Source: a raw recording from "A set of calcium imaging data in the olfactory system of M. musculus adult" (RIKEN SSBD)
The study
In vivo two-photon GCaMP imaging of the adult mouse olfactory system, at sensory neuron cell bodies, their axon terminals in glomeruli, and mitral/tufted cells. The collection compares activity during nasal airflow (natural breathing, artificial sniffing or continuous flow) and during odors at several dilutions.

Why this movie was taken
It is one of many odor recordings, here a full field of the olfactory bulb in a living, tracheotomized mouse. GCaMP3 reports calcium in mitral/tufted cells (dendrites in glomeruli, inferred). Odor: citral 1:100 (dilution inferred from the file name). Artificial sniffing, one cycle per 0.6 s (inferred). Stimulus times are not recorded; onset near 55 s is inferred. Both panels show the same 509 x 509 µm field. Left: fluorescence, gray. Right: dF/F against the mean of 48-53 s; black no change, red +30%, yellow +80%, white +150% or more, blue -25%, cyan -50%. 88 frames, 0.429 s apart, 3-frame running mean, covering 39.9-77.3 s of an 81 s recording. Right panel blurred (4 µm), detector offset not subtracted; no motion or bleaching correction. Sniffs are not resolved; fast flicker or banding may be aliasing.

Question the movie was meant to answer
Does fluorescence in this field change around citral delivery and, if so, where, when and in which direction?

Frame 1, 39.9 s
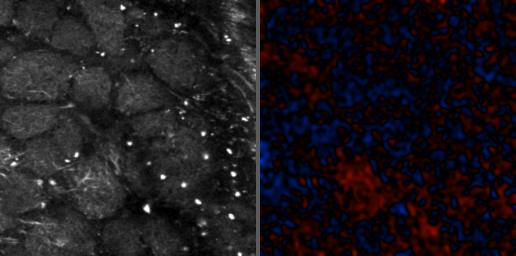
The glomerular layer of the olfactory bulb is at rest here, before the inferred citral onset. The rounded compartments packed side by side are glomeruli, seen as dim GCaMP3-filled neuropil divided by darker borders where periglomerular cells, glia and vessels probably lie. From other work, sensory axons expressing the same odorant receptor converge on one or two glomeruli per half-bulb and release glutamate onto mitral/tufted dendritic tufts. Calcium then enters those dendrites through glutamate receptors and voltage-gated channels, while local interneurons restrain both the axon terminals and the dendrites. An odor should therefore change a particular subset of glomeruli, upward by excitation or downward by inhibition. Citral tests which ones, while artificial sniffing keeps airflow regular and may itself drive some activity.

Most glomeruli now sit close to their later 48-53 s reference, with only grainy scatter. The glomerulus crossed by bright filaments, probably dendritic branches, is modestly above it, as are parts of a few others, while some neighbors are slightly below. These patches roughly follow glomerular territories, so they probably reflect spontaneous or airflow-driven fluctuation, although slow drift could contribute. The compact bright spots show no matching change, and their identity is uncertain.

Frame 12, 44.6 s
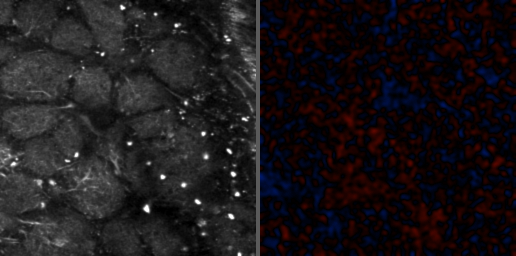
The mitral/tufted dendrites are still in their pre-odor state, and single glomeruli fluctuate around baseline with no lasting change. The filament-crossed glomerulus, raised at first, falls below its reference within about a second, returns near it, dips again around 42.5 s and ends close to baseline, slightly raised in part. The dip fills much of that glomerulus while some neighbors are near or above reference. This suggests that the dendrites within it vary together, as expected if they share input from the same sensory axons and are coupled locally, which other work has shown.

These reversals make slow drift or bleaching a poor explanation for this glomerulus. Spontaneous bursts, or sniff-driven calcium sampled too slowly and aliased, fit better; small tissue movement is not excluded, although the glomeruli hold their positions. The dips need not mean inhibition, since they may only be pauses between active periods. A citral response would have to outlast or exceed this flicker.

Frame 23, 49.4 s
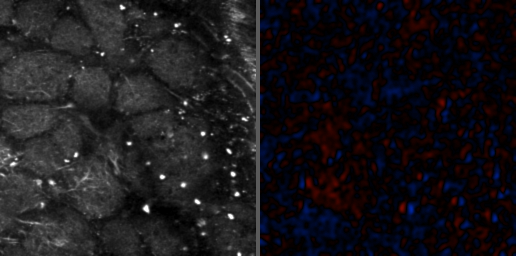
The mitral/tufted dendrites are still at pre-odor baseline, but their fluctuation now looks more rhythmic. The filament-crossed glomerulus dips partly near 45.5 s and across nearly its whole territory at 46.8 s, recovers by 47.6 s, dips again at 48.5 s and is partly raised by 49.4 s. Dips about 1.5 s apart, as between the two earlier ones, match the beat expected if the inferred 0.6 s sniff is sampled every 0.429 s. Airflow-driven calcium entry at each sniff, probably through mechanically sensitive sensory axons as known from other work, is therefore a stronger candidate than spontaneous bursts.

The small glomerulus above it falls and rises with it in the last second, while the neighbor to its side is low when it has recovered, so the rhythm is not shared in phase across the field. Paired gains and losses flanking the compact spots reveal slight tissue movement, which may exaggerate the final rise. No glomerulus holds a change.

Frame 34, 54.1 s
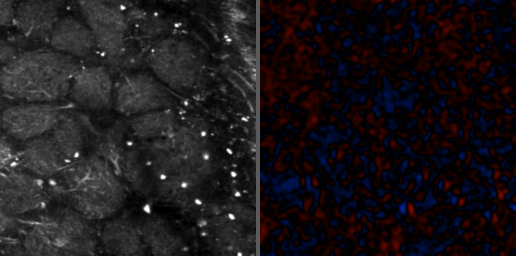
The mitral/tufted dendrites remain in their pre-odor state, with weak, reversing changes and no glomerulus holding a gain or loss just before the inferred citral onset. The filament-crossed glomerulus is raised from 49.4 to 51.1 s, most at 50.6 s (about +7%), below reference from 51.5 to 53.2 s and mixed by 54.1 s. The dip due near 50 s is missing, but within this slower swing its minima near 51.5 and 52.8 s still fall on the earlier 1.5 s rhythm. Airflow-driven calcium entry at each sniff therefore remains the best candidate, with irregular spontaneous activity or airflow drive of varying strength probably adding the slower swing. The frames report the rhythm, not the airflow itself.

The adjacent glomeruli below it move oppositely, low at 49.4 s and raised at 53.2 s, then fading. That could reflect different sniff timing or lateral inhibition, but the frames cannot separate these. The paired gains and losses at the compact spots have reversed, so the tissue has shifted slightly back, and a small focus change may add to these swings.

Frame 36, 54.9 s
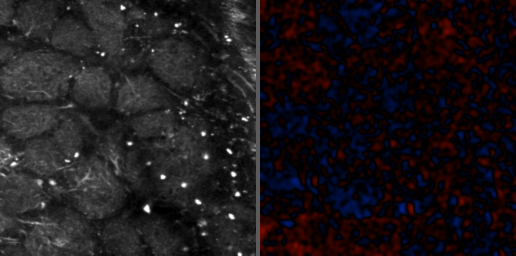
The mitral/tufted dendrites have not yet shown a recognizable citral response as the inferred onset arrives. The filament-crossed glomerulus goes from mixed to below reference across most of its territory at 54.5 s, and stays low mainly in its lower part at 54.9 s. This is no deeper than its earlier dips, so it is probably another lull in ongoing input; the start of odor-driven inhibition would have to persist to be distinguished.

The glomeruli just below it are mildly raised at the same time, repeating their opposite behavior. The gain-and-loss pair at the nearby compact spot hardly changes, so a fresh sideways tissue shift is a poor explanation for this dip, though focus remains possible. Farther away, a glomerulus at the upper edge becomes slightly low, while the large one toward the upper side stays weakly raised. These mixed, small changes fit baseline fluctuation, and the three-frame averaging would blur any abrupt onset here.

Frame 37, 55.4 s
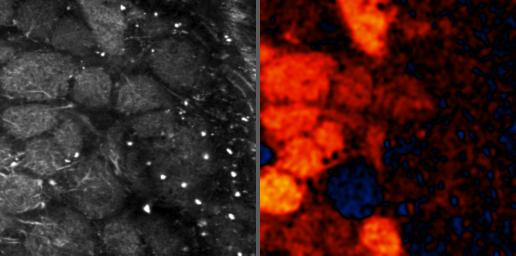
Citral has probably reached the sensory axons: a subset of glomeruli now lights up together, far above the earlier flicker. In one frame step GCaMP3 rises by very roughly 30-70% in the mitral/tufted dendrites of the lateral cluster, an upper-edge glomerulus and one near the lower edge. The lower glomerulus of the cluster, slightly low at 54.9 s, is now strongest. Glutamate from the axons is probably driving calcium entry; averaging blurs the onset and probably understates the jump.

The gains stop at glomerular borders, as expected if each glomerulus has its own receptor input, and they argue against movement or a change in illumination. Intermediate neighbors rise weakly, and the far side stays flat. Two compact spots within the active cluster do not rise, so they are probably not responding dendrites.

The filament-crossed glomerulus instead falls more uniformly, and a small one at the field edge falls too. Interneuron inhibition is plausible, but the drop resembles earlier lulls and must persist.

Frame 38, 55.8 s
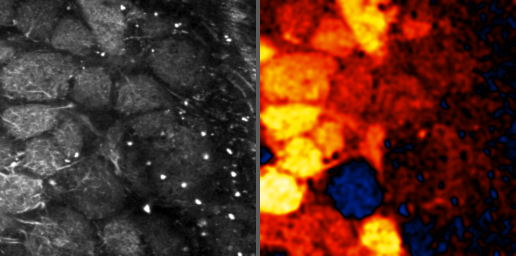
The citral response is building and spreading, with mitral/tufted dendrites gaining calcium at different rates in different glomeruli. In the lateral cluster the lower glomerulus, still strongest, passes roughly +100%. The two upper ones were similar a frame ago, but the smaller now nears +80-90% while the large one reaches only about +50-60%. Receptor affinity and local inhibition probably set these differences; the running average smooths the climb.

A glomerulus beside the active upper-edge one was flat at 55.4 s and now rises about 40%. Averaging affects all glomeruli alike, so this one truly lags, perhaps through weaker or slower axon input. Its intermediate neighbors below barely gain, so the spread is selective. Weak gains between glomeruli may be dendrites, interneurons or out-of-focus light.

The filament-crossed glomerulus stays low across its whole territory despite brightening neighbors. That favors inhibition, but about 1.3 s only matches its longest earlier lull. A dim area near the lower edge, beside the active glomerulus there, also begins to dip.

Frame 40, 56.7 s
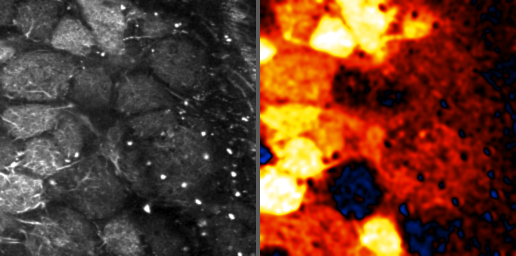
The citral response is now separating into early, late and brief components. The glomerulus that lagged beside the active upper-edge one climbs from about +50% to nearly +150%, overtaking most early responders. Weak input is therefore unlikely: its mitral/tufted dendrites are recruited about half a second after the strongest glomerulus, close to one inferred sniff, but strongly, perhaps by slower odor binding or gradual escape from inhibition.

The large lateral glomerulus instead reaches only about +65% before slipping back. The tapered one directly below it peaks near +100% at 56.2 s and is already falling, while the strongest nears the top of the scale. The two intermediate neighbors hold a weak gain until 56.2 s, then drop close to baseline; averaging hides a sharper fall. Delayed interneuron inhibition could explain this, as could a fall in axon input or sniff-locked input. The broad area holding many compact spots gains weakly, possibly partly through out-of-focus light.

The filament-crossed glomerulus deepens to about -8 to -9%, roughly twice its earlier lulls, then shallows to about -3%. It has stayed low for about 2.1 s, longer than those lulls, which strengthens the case for suppression.

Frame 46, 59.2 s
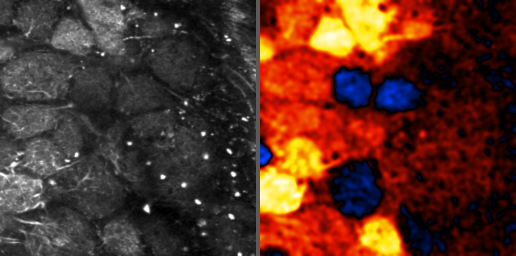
Citral now drives sustained suppression alongside excitation. The two intermediate glomeruli, which briefly gained calcium and then lost it, fall below reference across their whole territories by 57.1 s. They reach about -12% by 58 s and -13 to -15% by 59.2 s. The small field-edge territory, low since the onset, sinks further, to about -19%. These drops outlast several inferred sniffs, so a sniff-locked dip is unlikely. Brief excitation followed by delayed interneuron inhibition could explain the pair, but in other work suppressed mitral/tufted calcium nearly always came with reduced glutamate signal (PMC8059884), so loss of axon input is at least as likely. A fall this far below rest implies that these mitral/tufted dendrites had ongoing calcium entry before the odor.

The filament-crossed glomerulus, low from the start, dips again to about -8% near 57.5 s, then partly eases but stays low, which further favors real suppression.

Excited glomeruli decline at different rates. The tapered lateral glomerulus falls from roughly +80% to +40%, while the strongest and the late riser stay above about +110%. The broad area holding compact spots fades toward baseline. Receptor adaptation, falling odor concentration or growing inhibition could each contribute.

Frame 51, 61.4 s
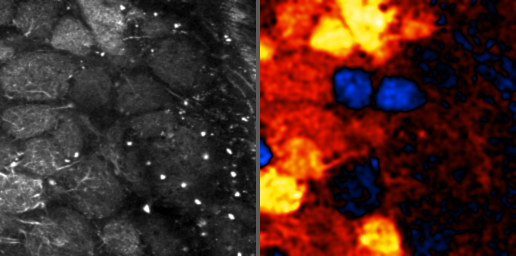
Citral-driven excitation is now waning slowly while the strongest suppression persists. The strongest lateral glomerulus falls to about +85-90%, the small round one just above it loses its bright peak, and the weaker gains around them shrink. Of the two active glomeruli at the upper edge, the late riser weakens from about +125% to +100% while its neighbor ends near its starting level, so the two reach parity. Such unequal decay argues against a falling odor concentration as the only cause; receptor adaptation and local inhibition probably differ between glomeruli. The neighbor also swings by 10-20 points, peaking near 60.1 and 61.4 s, close to the 1.5 s period seen before the odor, so its drive is probably renewed at each sniff.

The two intermediate glomeruli stay near their lowest level, about -15 to -18%, now for over 4 s. Their suppression is not simply tracking the fading excitation; loss of axon input or prolonged interneuron inhibition could sustain it.

The filament-crossed glomerulus eases, dips again at 60.5 s and then recovers partly toward reference. Its relief is probably real because the far side drifts slightly down meanwhile, although a small gain-and-loss pair at its border suggests slight movement.

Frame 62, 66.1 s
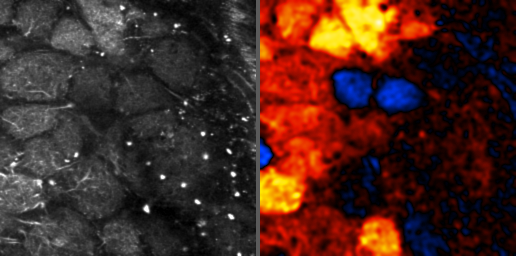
The citral response has become a slowly changing, sustained state, with excitation easing while suppression holds. Mitral/tufted dendrites in the strongest lateral glomerulus decline gradually to roughly +65-70%, and those in the small round one just above and the lower-edge glomerulus also weaken. The late riser stays near its 61.4 s level, so decay still differs between glomeruli. No glomerulus drops abruptly, so nothing here marks the end of the odor; receptor adaptation or slow odor loss could explain the decline.

Excited glomeruli keep rising and falling about every 1.5 s, the beat expected from an undersampled 0.6 s sniff. The upper-edge pair does so out of step, by roughly a third of a cycle, so odor input is probably renewed at each sniff with timing that differs between glomeruli, although undersampling hides their true order.

The two intermediate glomeruli, suppressed for about 9 s at about -15 to -18%, show almost none of this rhythm, as expected if their ongoing drive has been lost or shut off. The small field-edge territory is deepest, about -24%. The filament-crossed glomerulus keeps its rhythm while low, dips at 65.3 s, then returns to reference by 66.1 s.

A thin process leaving the small round lateral glomerulus dims along with it, so it is probably one of its dendrites, although slight movement may contribute.

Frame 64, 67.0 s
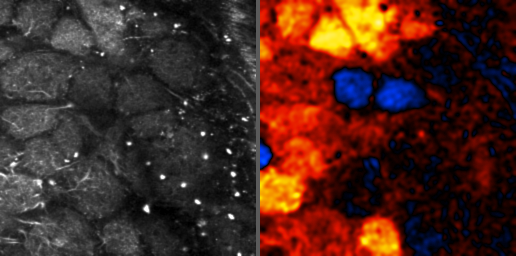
The citral response stays in its slowly easing state, with no sign yet of odor offset. Mitral/tufted dendrites in the strongest lateral glomerulus lose a little calcium, ending near +60%, and the weakly excited large one falls by only a few points, while the late riser and the lower-edge glomerulus barely change. The larger upper-edge glomerulus drops from about +83% to +71%, but this falls on the trough of its sniff-like rhythm, so it need not mean lost input. The losses are close to this rhythmic flicker, but the one in the strongest glomerulus continues its earlier decline, so continuing adaptation or slow odor loss remains enough to explain it.

The two intermediate glomeruli remain uniformly suppressed, now for about 10 s, and the small field-edge territory also stays low. Whatever holds them down, tonic inhibition or missing axon input, has not visibly weakened. The filament-crossed glomerulus dips faintly in part at 66.6 s and is back at reference by 67.0 s. That is small enough to be resumed baseline fluctuation, so it no longer shows the sustained suppression seen earlier.

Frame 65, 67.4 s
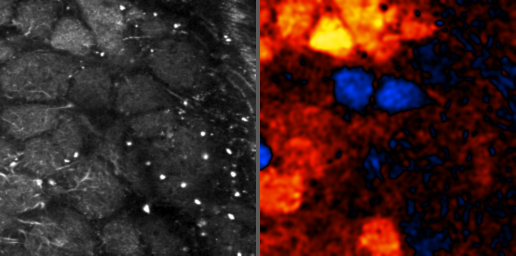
Citral drive is probably ending: excited mitral/tufted dendrites lose calcium together in one frame step, far faster than the slow easing before. The strongest lateral glomerulus falls from very roughly +60% to +35%, the lower-edge one from +55% to +35%, and the weakly excited lateral glomeruli drop, the large upper one almost to reference. Adaptation alone would hardly synchronize glomeruli that had been decaying at different rates, and the fall is larger than their rhythmic swings, so reduced axonal glutamate release as odor leaves is more likely; that the loss lasts remains to be seen. GCaMP3 decay and averaging would smooth the fall.

The upper-edge pair separates: the smaller, wedge-shaped glomerulus holds while its larger neighbor weakens from about +70% to +50%, suggesting unequal loss of input or slower calcium clearance.

The two intermediate glomeruli and the small field-edge territory stay suppressed without visible recovery, which argues against a general illumination drop. Inhibition, or missing axon input, may outlast the excitation. The filament-crossed glomerulus remains near reference, with only patchy dips.

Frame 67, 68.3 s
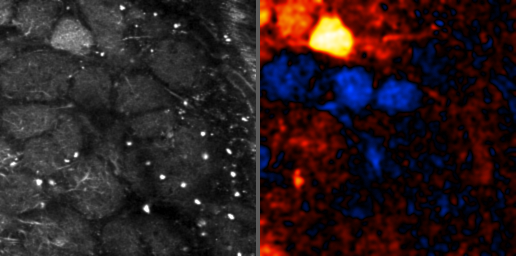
Citral drive is now collapsing in most glomeruli, which supports odor offset over a sniff dip, but one glomerulus responds in the opposite direction. The strongest lateral glomerulus and the lower-edge one lose most of their remaining calcium and are close to reference by 68.3 s. The larger of the upper-edge pair keeps falling, from about +50% to +10%. Its wedge-shaped partner instead climbs from roughly +95% to +130%. Release from inhibition, as neighboring drive fades, could produce this off-type gain; late axon input is another possibility. A third glomerulus in the upper corner simply holds near +50%, so the fall is not general.

The large upper lateral glomerulus goes past reference to about -8%, so its mitral/tufted dendrites are now mildly suppressed after weak excitation, perhaps by outlasting interneuron inhibition or reduced resting input. The two intermediate glomeruli stay low, while the small field-edge territory begins to recover.

A compact spot bordering the strongest lateral glomerulus, already raised during the odor, brightens further to about +55% as that glomerulus fades. It may be a separately active cell or process; the other compact spots stay sharp and in place, so a focus shift is less likely.

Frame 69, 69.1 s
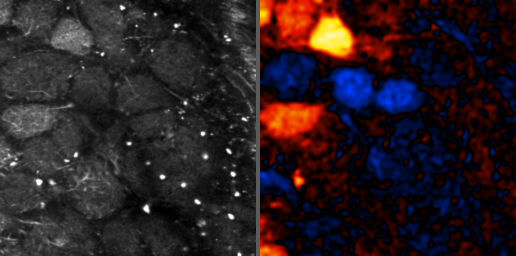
A post-odor rebound is probably starting in one glomerulus. The tapered lateral glomerulus, whose citral excitation had faded close to reference by 68.3 s, regains a weak signal across its territory at 68.7 s and reaches roughly +40-45% by 69.1 s. The gain fills this glomerulus and stops at its borders, while the strongest lateral glomerulus below stays at or just under reference and the large one above stays mildly suppressed, so movement or general light change is unlikely. Release from inhibition, or renewed axon input from lingering odor, could drive calcium entry; averaging blurs its onset.

The wedge-shaped glomerulus has passed its peak and eases to about +110%, so the two off-type gains are not synchronous. The two intermediate glomeruli remain suppressed, so recovery is not general. A strand running from below them toward the filament-crossed glomerulus is also about 10% below reference, perhaps a dendrite losing calcium, though slight movement could contribute. The small field-edge territory returns near reference, so its suppression, unlike theirs, largely ends with the excitation. The upper part of the strongest lateral glomerulus slips below reference by about 8%, a possible undershoot as its drive ends.

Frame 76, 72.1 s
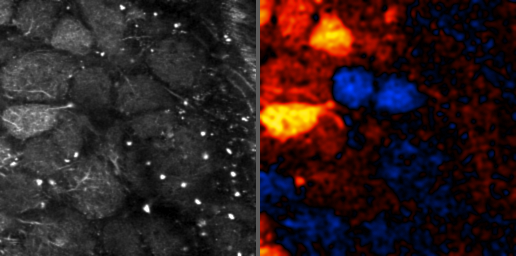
The post-odor rebound is strengthening and recruiting a second glomerulus. Mitral/tufted dendrites in the tapered lateral glomerulus climb from roughly +45% to +70%, mostly by 70.9 s, ease slightly, then rise again by 72.1 s. The large glomerulus above loses its mild suppression by about 70.4 s and passes reference to about +15%, so its suppression was transient. The tapered glomerulus's peaks at 70.9 and 72.1 s fall on its sniff-like rhythm, so the last step up probably reflects sniff timing on top of a slower gain, which release from interneuron inhibition or late axon input could drive.

The tapered glomerulus's process brightens too, as does a curved one beginning near its tip and skirting the round glomerulus below. It may be another dendrite of the same cells, but continuity is uncertain.

The wedge-shaped glomerulus instead decays to about +70%, and the upper-corner one eases to about +30%, so off-type activity differs in timing between glomeruli. The two intermediate glomeruli remain suppressed, now for about 15 s, well beyond the inferred offset. The strongest lateral glomerulus sits about 7% below reference, and a weak dip develops in a territory near the lower edge; slight focus drift could contribute.

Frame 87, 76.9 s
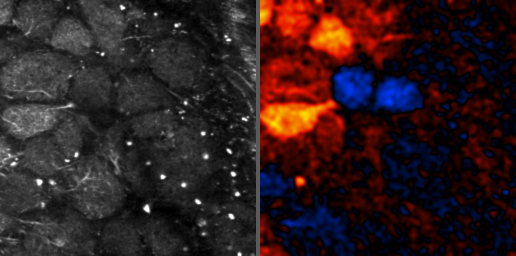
The post-odor rebound has passed its peak and is decaying slowly, while suppression persists elsewhere. GCaMP3 in the tapered lateral glomerulus eases from about +70% to +55%, and the wedge-shaped one falls from about +70% to +60%. Decay over several seconds is slower than GCaMP3 clearance alone would explain, so the mitral/tufted dendrites probably still receive input or remain depolarized. The tapered glomerulus's fall is uneven, with a slight uptick by 76.9 s, because the 1.5 s rhythm rides on it, so sniff-driven input probably continues. The large lateral glomerulus holds at about +15%, so despite their joint rise it and the tapered one are not tightly locked. The curved process stays raised with little change. The upper-corner glomerulus also holds near +30%.

The two intermediate glomeruli show no recovery after about 20 s, nearly 10 s past the inferred offset. Prolonged inhibition, lost axon input or depressed axonal release could each explain this; lingering odor is possible too. The weak dip near the lower edge comes and goes, suggesting resumed fluctuation rather than a lasting response.

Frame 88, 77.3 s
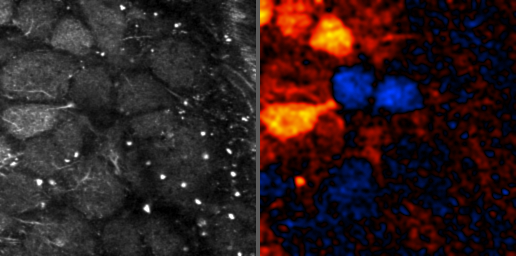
Ongoing, odor-independent activity is probably still running in the filament-crossed glomerulus: its mitral/tufted dendrites go from about 4% above reference at 76.9 s to about 6% below it across nearly the whole territory by 77.3 s. The drop stops at the glomerular border while tissue just above is weakly raised, so a general light change is unlikely, though a small focus shift is possible. It falls near a trough of the 1.5 s rhythm this glomerulus has kept since before the odor, so a low point in airflow-driven input fits better than renewed suppression, but it is somewhat deeper than recent troughs and the movie ends before showing whether it reverses.

The tapered lateral and wedge-shaped glomeruli hold their post-odor gains within flicker, so their slow decay is incomplete. The two intermediate glomeruli remain suppressed, still without recovery about 10 s past the inferred offset. The field therefore ends away from its pre-odor state: citral's effect outlasts its probable delivery in both directions, glomerulus by glomerulus, through persistent inhibition, altered axon input or lingering odor.

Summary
In each glomerulus, sensory axons, normally sharing one odorant receptor, excite mitral/tufted dendrites while interneurons restrain both. GCaMP3 reports the net calcium, with axon input and inhibition only inferred. ("Lateral" in these notes means the cluster at the side of the field, not an anatomical axis.) From 39.9 to 54.9 s the dendrites fluctuated weakly, partly with a 1.5 s beat expected from an undersampled 0.6 s sniff. At 55.4 s, probably as citral arrived, several glomeruli gained calcium within one frame step, some soon passing +100%. Two adjacent intermediate glomeruli rose weakly, then fell below rest by 57.1 s and stayed there. The filament-crossed glomerulus dipped weakly, about 4-9% below rest, then recovered; a field-edge territory fell about 25% and recovered near offset. Excitation eased until about 67 s and collapsed in several glomeruli by 68.3 s, suggesting odor offset, while the wedge-shaped upper glomerulus rose again to about +130%. The tapered glomerulus directly below the large lateral one, which had peaked near +100% at onset and settled near +35%, fell to near rest and then, from 68.7 s, rebounded to about +70%. Gains and suppression remained at 77.3 s.

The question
Yes: fluorescence changes around the inferred citral delivery, in both directions. Compare 54.9 s, with weak flicker, with 55.4 s and 61.4 s: upper-edge, lateral and lower-edge glomeruli gain calcium, the intermediate pair loses it, and the far side stays nearly flat. At 68.3 s most excitation has gone but the wedge-shaped glomerulus is brighter. At 77.3 s off-type gains and suppression persist. Two other citral trials of the same field repeat the onset, the offset and most glomerular patterns to within about a frame, so the response is locked to the trial schedule. With no blank or recorded stimulus times, citral itself is very likely but not proven to be the cause. Sharp glomerular borders argue against movement or bleaching. Percentages are approximate, probably underestimates, because detector offset remains.

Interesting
1. The intermediate pair stays about 13-18% below rest for 20 s, beyond the inferred offset. One member does so in all three trials, but the other was excited to about +130% in another trial and did not show this deep suppression. Elsewhere, mitral/tufted suppression mostly accompanies reduced glutamate (PMC8059884), so lost axon input is as likely as inhibition. Image axon calcium or glutamate alongside the dendrites, block GABA receptors locally, and record airflow and odor.

2. Gains near offset take two forms, repeated in all three trials: the wedge-shaped glomerulus, already excited, peaks near 68.3 s, while the tapered one rises later. The large glomerulus above the latter switches from excitation to mild suppression to a weak gain. Release from inhibition or late axon input could explain this. Vary odor duration, add blanks, and image axons.

3. Excited glomeruli and the filament-crossed one carry the 1.5 s beat, each with its own phase, while the suppressed pair loses nearly all of it. Elsewhere, airflow drives sensory axons in about half of glomeruli (PMC13116878), so sniff-locked input that stops in the suppressed glomeruli is plausible. Undersampling hides true timing; image faster with airflow recorded.

4. One compact spot beside the strongest lateral glomerulus rises during odor, brightens as that glomerulus fades and is still raised at 77.3 s. It repeats in the other trials, so a chance focus shift is unlikely; its identity is unknown. Repeat with volumetric imaging and a calcium-insensitive label.

